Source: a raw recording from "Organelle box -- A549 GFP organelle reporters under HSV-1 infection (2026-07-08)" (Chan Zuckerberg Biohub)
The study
Live A549 human lung adenocarcinoma cells, each well carrying one GFP-tagged organelle marker, are left uninfected or given mCherry-tagged herpes simplex virus 1 (HSV-1) at MOI 3 and imaged on a spinning-disk confocal.

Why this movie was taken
It is one of 32 infected fields (wells B4, C4) filmed with the peroxisome marker PEX3; 18 uninfected fields (A4, D4) are the controls. The collection records organelles, cell shape, nuclei and viral signal together over time. Nobody chose this field for what it shows; it may be uneventful. Top left: GFP-PEX3 (peroxisomes), a maximum projection that may not span the whole cell depth. Top right: label-free phase, one plane. Bottom left: viral mCherry, a reporter of infected cells, one plane. Bottom right: Hoechst (DNA), one plane. Seven frames, at 0, 3, 6, 9, 12, 15 and 18 h after virus was added; 0.351 µm per pixel. Cells can move, divide or detach unseen between frames. Fluorescence has fixed contrast and gamma 0.7, and the brightest parts can saturate. Bleaching, drift and focus are not corrected.

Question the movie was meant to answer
Do peroxisome signal and distribution, cell shape, nuclei and viral mCherry change over 18 h after virus addition, and if so when and in which cells?

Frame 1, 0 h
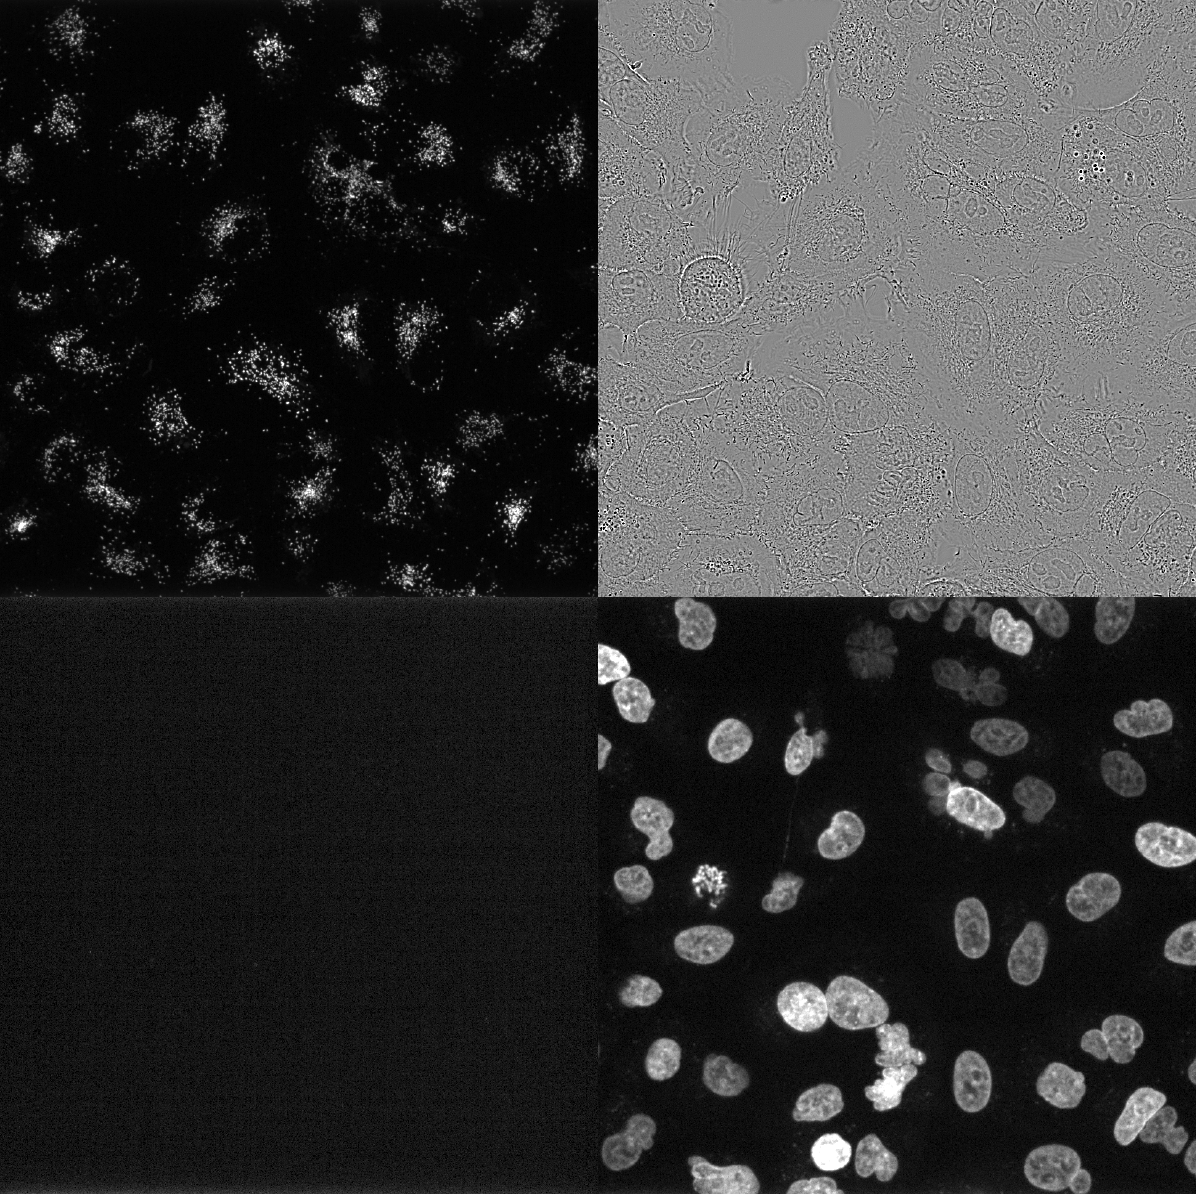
These A549 lung carcinoma cells carry GFP-PEX3, a peroxisomal membrane protein that helps insert other membrane proteins by docking their carrier, PEX19. Peroxisomes break down very long-chain fatty acids, handle peroxide, help make ether lipids and host the antiviral adaptor MAVS. HSV-1 delivers its genome to the nucleus, where it is transcribed and replicated. In other HSV-1 infections, replication compartments displace host chromatin, cells round up, and peroxisome numbers can rise late, probably supplying lipids for virion envelopes. The experiment asks whether these changes appear here, and whether they track with viral mCherry.

At virus addition the cells look uninfected: mCherry shows only background, as expected before viral gene expression. Most cells are flat and well spread in a nearly continuous layer, with discrete peroxisomes concentrated beside the nucleus and thinning outward. The population is still cycling; one cell has rounded up on retraction fibres with condensed chromosomes, probably in prometaphase, and its peroxisomes form a sparse ring around them. Several cells already have lobed or multiple nuclei, and a thin DNA thread seems to link two nuclei, suggesting earlier faulty divisions. These abnormalities precede any plausible viral effect, so irregular nuclei alone cannot later be taken as a sign of infection.

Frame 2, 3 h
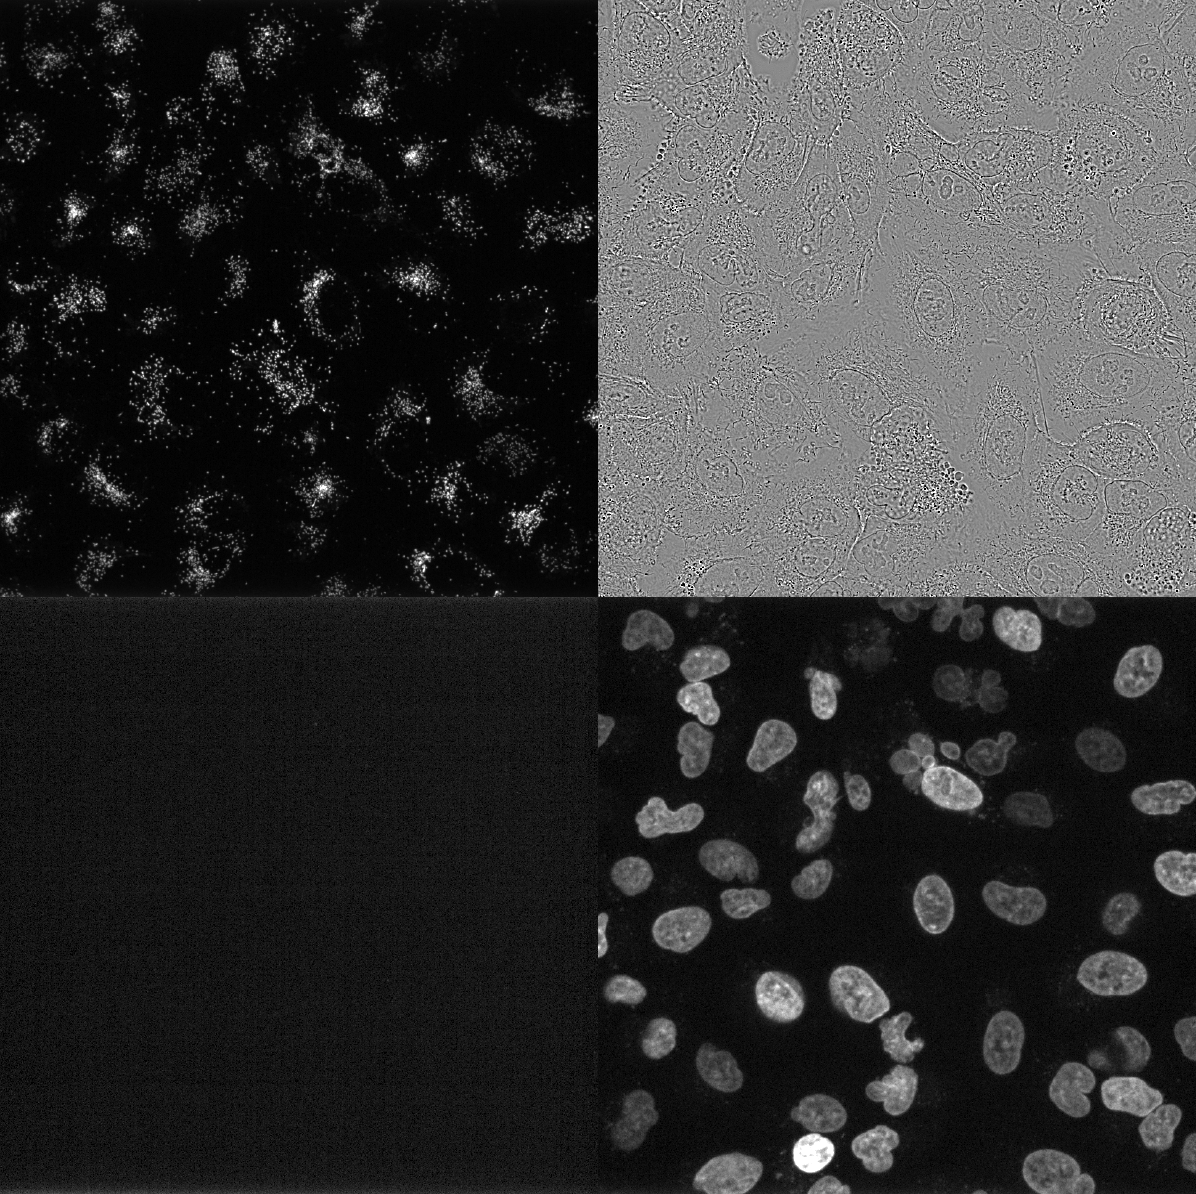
Three hours in, the cells are still migrating and dividing, and none shows a detectable viral reporter. mCherry stays at background everywhere. In other HSV-1 infections, genomes have usually reached nuclei and immediate-early and early genes are being expressed by now, so this silence probably reflects reporter timing or sensitivity and does not show that cells escaped infection.

The prometaphase cell has left mitosis: its rounded body and condensed chromosomes are gone, and two interphase nuclei nearby are probably its daughters, though the division itself was not seen. Neighbours have crept into open spaces, and two nuclei that touched have separated. The long DNA thread is no longer visible; it may have broken or left the focal plane.

Peroxisomes remain discrete and mostly perinuclear, with no population-wide rise or dispersal. One cell with lobed nuclei has become thick, granular and vesicle-rich. This could be stress or early viral injury, but its nuclei were already abnormal at 0 h, so infection cannot be inferred. Most nuclei keep ordinary chromatin texture.

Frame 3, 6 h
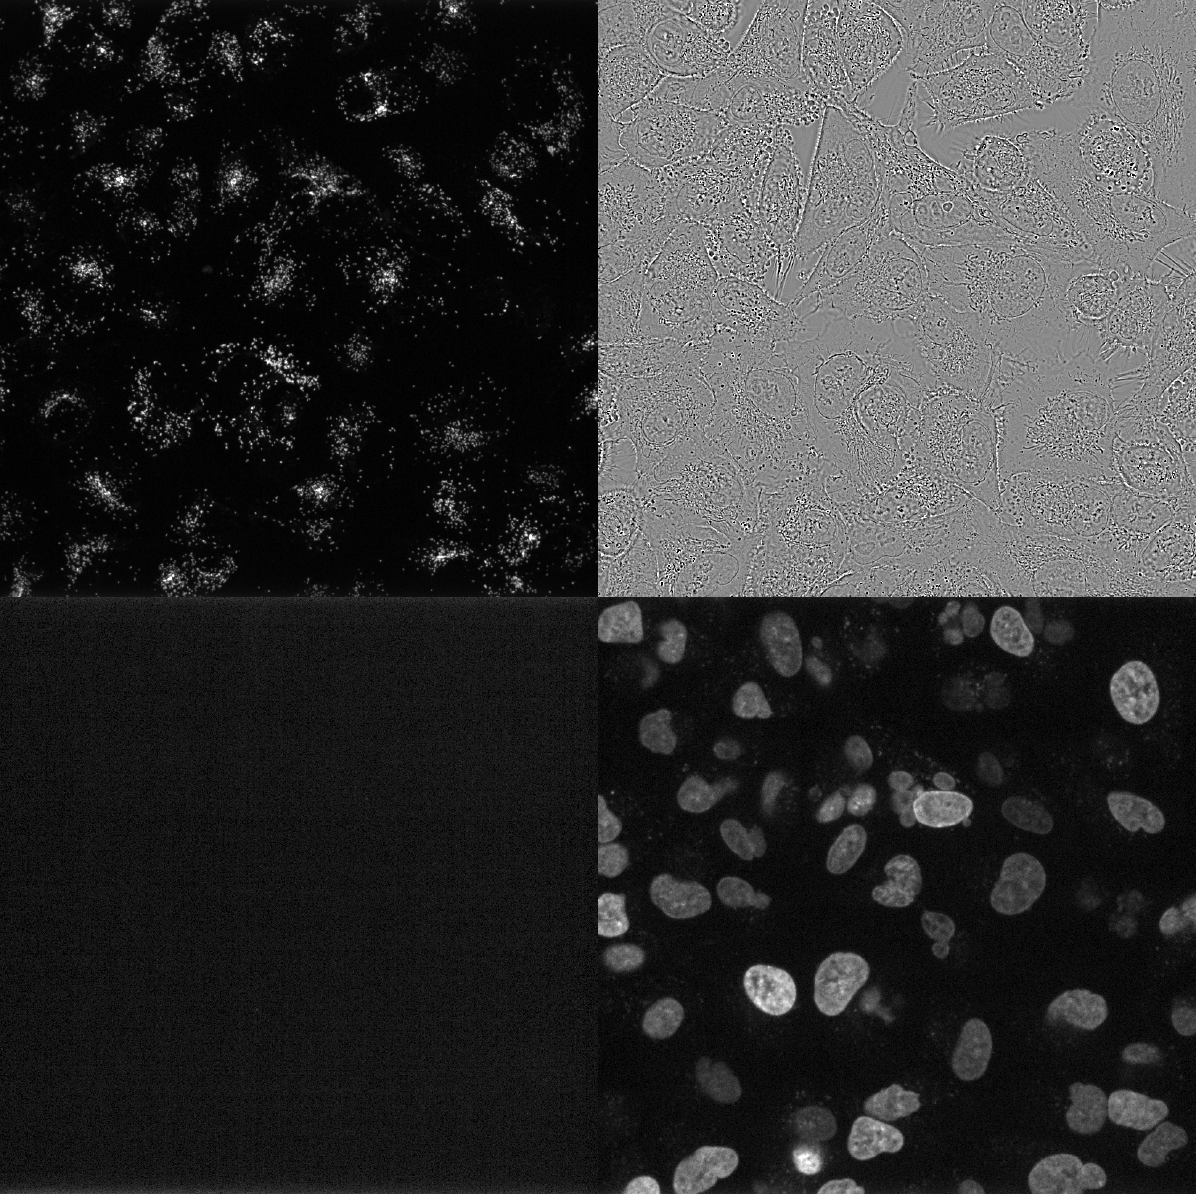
Six hours in, the cells are pulling in some of their margins while infection remains unreported: mCherry is still at background in every cell. Several cells now have sharper, thicker borders, and some have left retraction fibres beside newly opened gaps. A few have already become compact and thick. In other HSV-1 infections, loss of adhesion can begin around this time, but migrating A549 cells also retract their trailing edges. Most here remain spread and still cover nearly the whole field, so this is not yet clear cytopathic rounding.

The thick, vesicle-rich cell has probably respread: a flatter but still granular cell lies in its place over a lobed nucleus. The second lobed nucleus that lay beside it is gone from there, and only a dim, irregular DNA fragment remains nearby, so that nucleus may have broken down or left the focal plane. Near the lower edge, an already bright, compact nucleus has shrunk to about a third of its area, from roughly 150 to 50 µm², probably a single dying cell.

Peroxisomes remain discrete; some cells spread them around the nucleus while others keep tight juxtanuclear clusters, with no shared shift. Many nuclei look dimmer and softer, as nuclei in uninfected wells also do by 6 h, so bleaching, dye loss or focus may explain it. The sharpest nuclei keep their chromatin texture, without obvious viral replication compartments.

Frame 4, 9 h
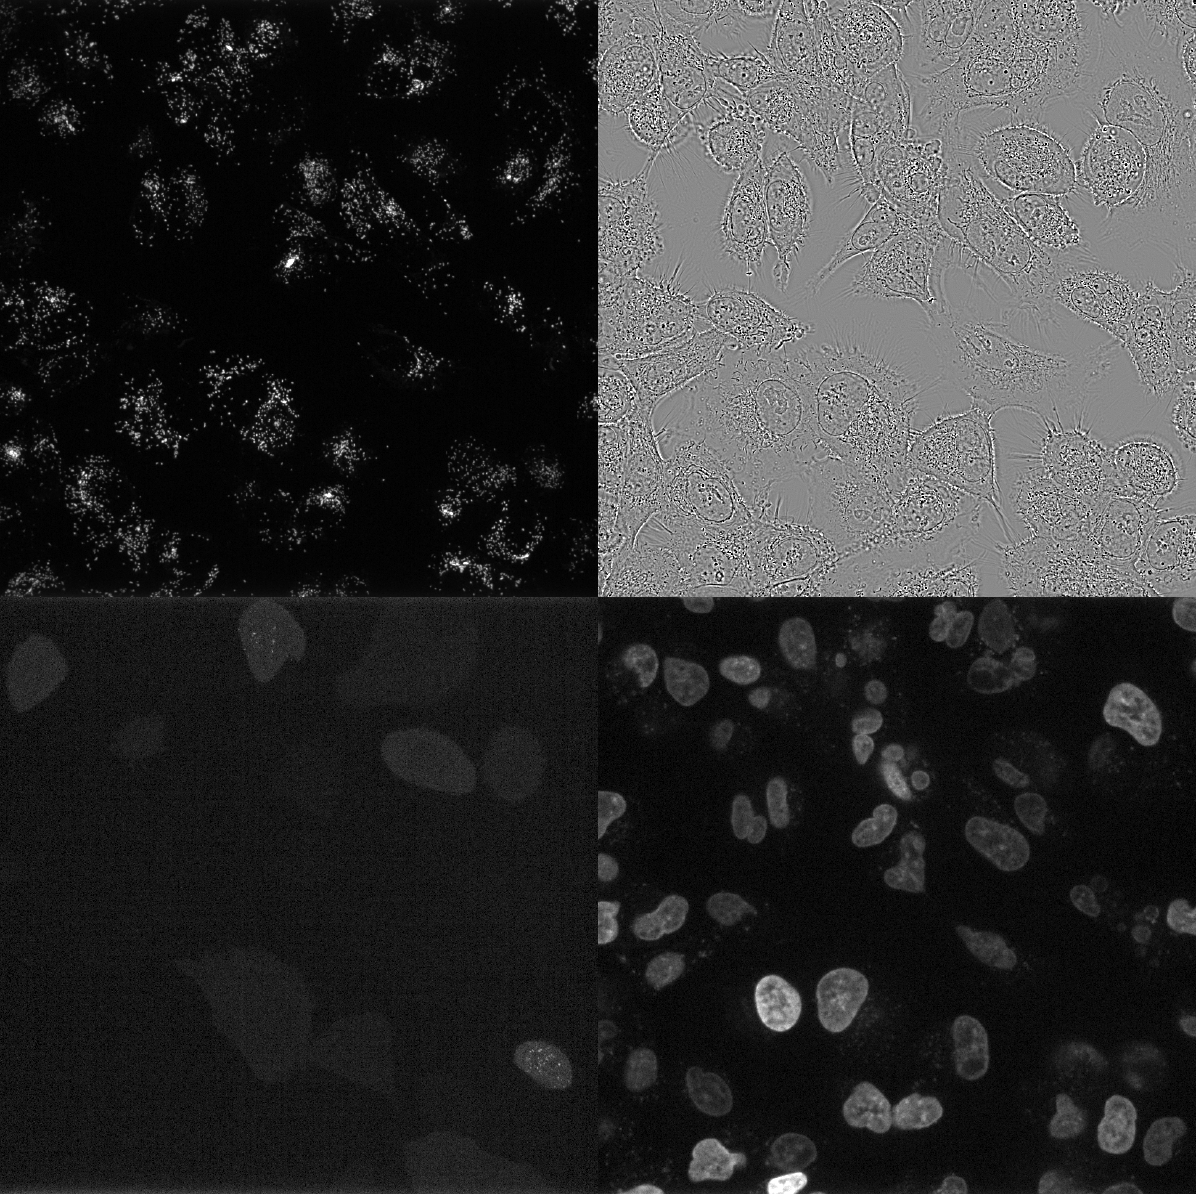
The virus has now switched on its reporter in a subset of cells, and the layer is losing cohesion. mCherry rises above background for the first time, filling whole cell bodies at unequal levels, so infection is advancing asynchronously. Many cells have pulled inward since 6 h, leaving broad gaps and retraction fibres. This makes the earlier margin retraction look more like the start of a cytopathic response, probably through weakened adhesion and a remodelled cytoskeleton.

The clearest reporter sits in compact or rounded cells, although thickness may add signal, while some broad, flat cells are faintly positive and spindly retracted cells show none. Shape and reporter are therefore only loosely linked. Two positive cells also contain mCherry puncta, perhaps viral assemblies or reporter aggregates.

Some nuclei now have darker interiors with brighter rims, including two in faintly positive cells; this could be chromatin displaced by replication compartments, but reporter-negative cells show it too. Peroxisomes, scattered or tightly clustered, show no consistent difference in positive cells.

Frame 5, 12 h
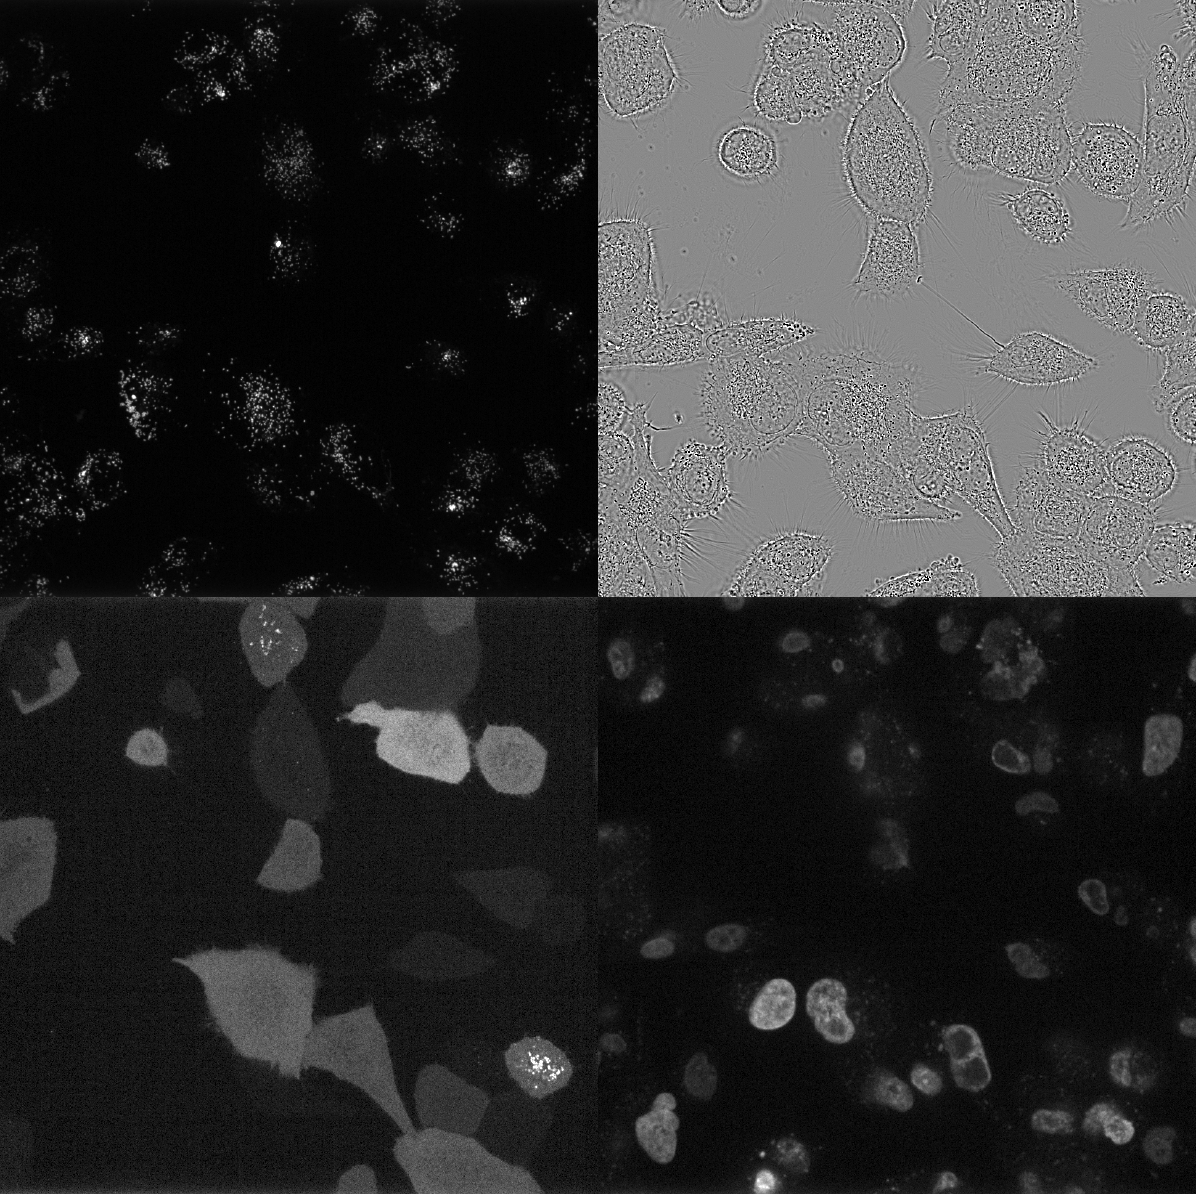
Viral gene expression is now accelerating: the mCherry reporter has risen sharply in cells that were faint at 9 h and now marks about half of the cell-covered area, against about a sixth before. The spread is still wide, since a broad, well-spread cell is strongly positive while its flat neighbour remains negative. Several spindly cells are now weakly positive, so the reporter-negative retracted cells at 9 h may have been infected but lagging.

Cytopathic retraction has deepened, and cells now cover about 71% of the field. Much of the upper layer has emptied, leaving compact cells, one rounded and isolated, joined by thin tethers; the missing cells detached or moved between frames. The same two cells keep their mCherry puncta, now brighter and larger, suggesting continued accumulation or aggregation of the viral product.

One positive triangular cell gives the best nuclear evidence so far: its DNA has moved to a bright rim and crossbar around two dark areas, probably replication compartments displacing chromatin. Elsewhere, thickened cells put many nuclei out of focus.

GFP-PEX3 now drops: its signal per cell-covered area is about 30% below 9 h and 40% below 6 h, and fewer peroxisomes are detected, whereas uninfected layers hold nearly steady. The most strongly positive cells are not the dimmest. HSV-1 shuts off host gene expression (PMC7925104), so cells may be making less GFP-PEX3, but thickened cells could also hide peroxisomes outside the projected depth.

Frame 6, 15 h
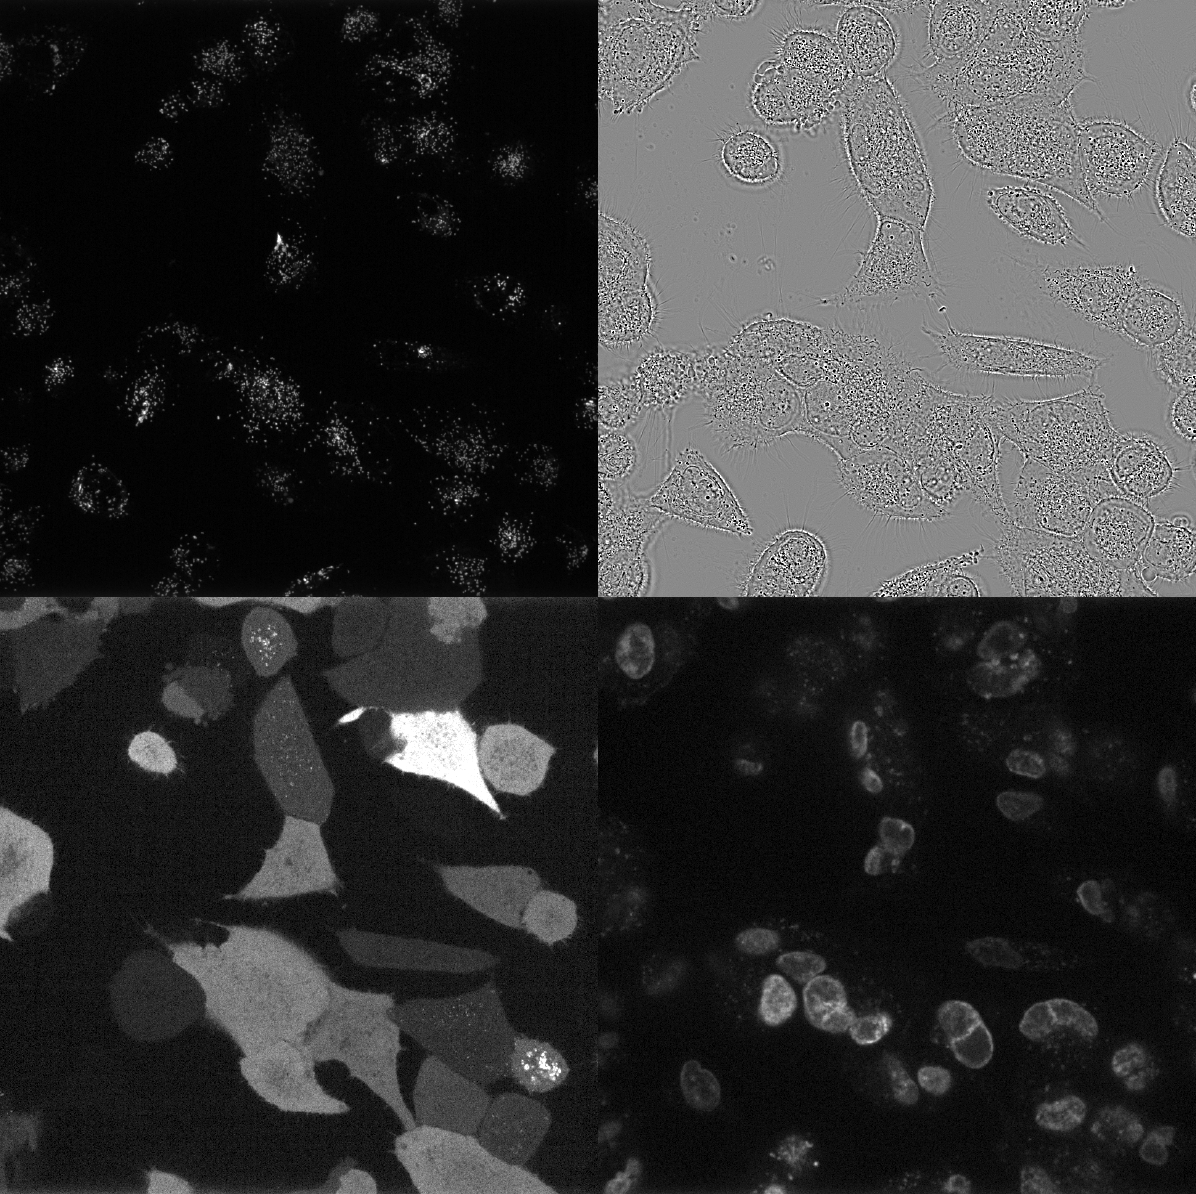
Infection now reaches most cells, with viral expression still climbing but cell retraction no longer advancing in step. mCherry has strengthened in nearly every cell positive at 12 h, saturating in one. A cell below the broad positive one has gone from barely above background to comparable brightness, probably through late but rapid expression, although cell fusion cannot be excluded. Fine puncta are now clear in at least two more weakly positive cells, while a few cells, including a triangular one, remain reporter-negative.

Several positive cells have spread or extended corners, and the central group forms a more continuous sheet, while total cell cover holds near 71%. Retraction is therefore partly reversible in individual cells and may include ordinary motility. One compact pair has knobby margins, perhaps blebbing.

Chromatin redistribution looks broader: the triangular positive cell keeps its rim and crossbar, and the broad positive cell's nucleus has a bright edge and internal strands, consistent with expanding replication compartments. Peroxisomes remain discrete, and GFP-PEX3 stays at the low level reached at 12 h, with no infection-linked increase.

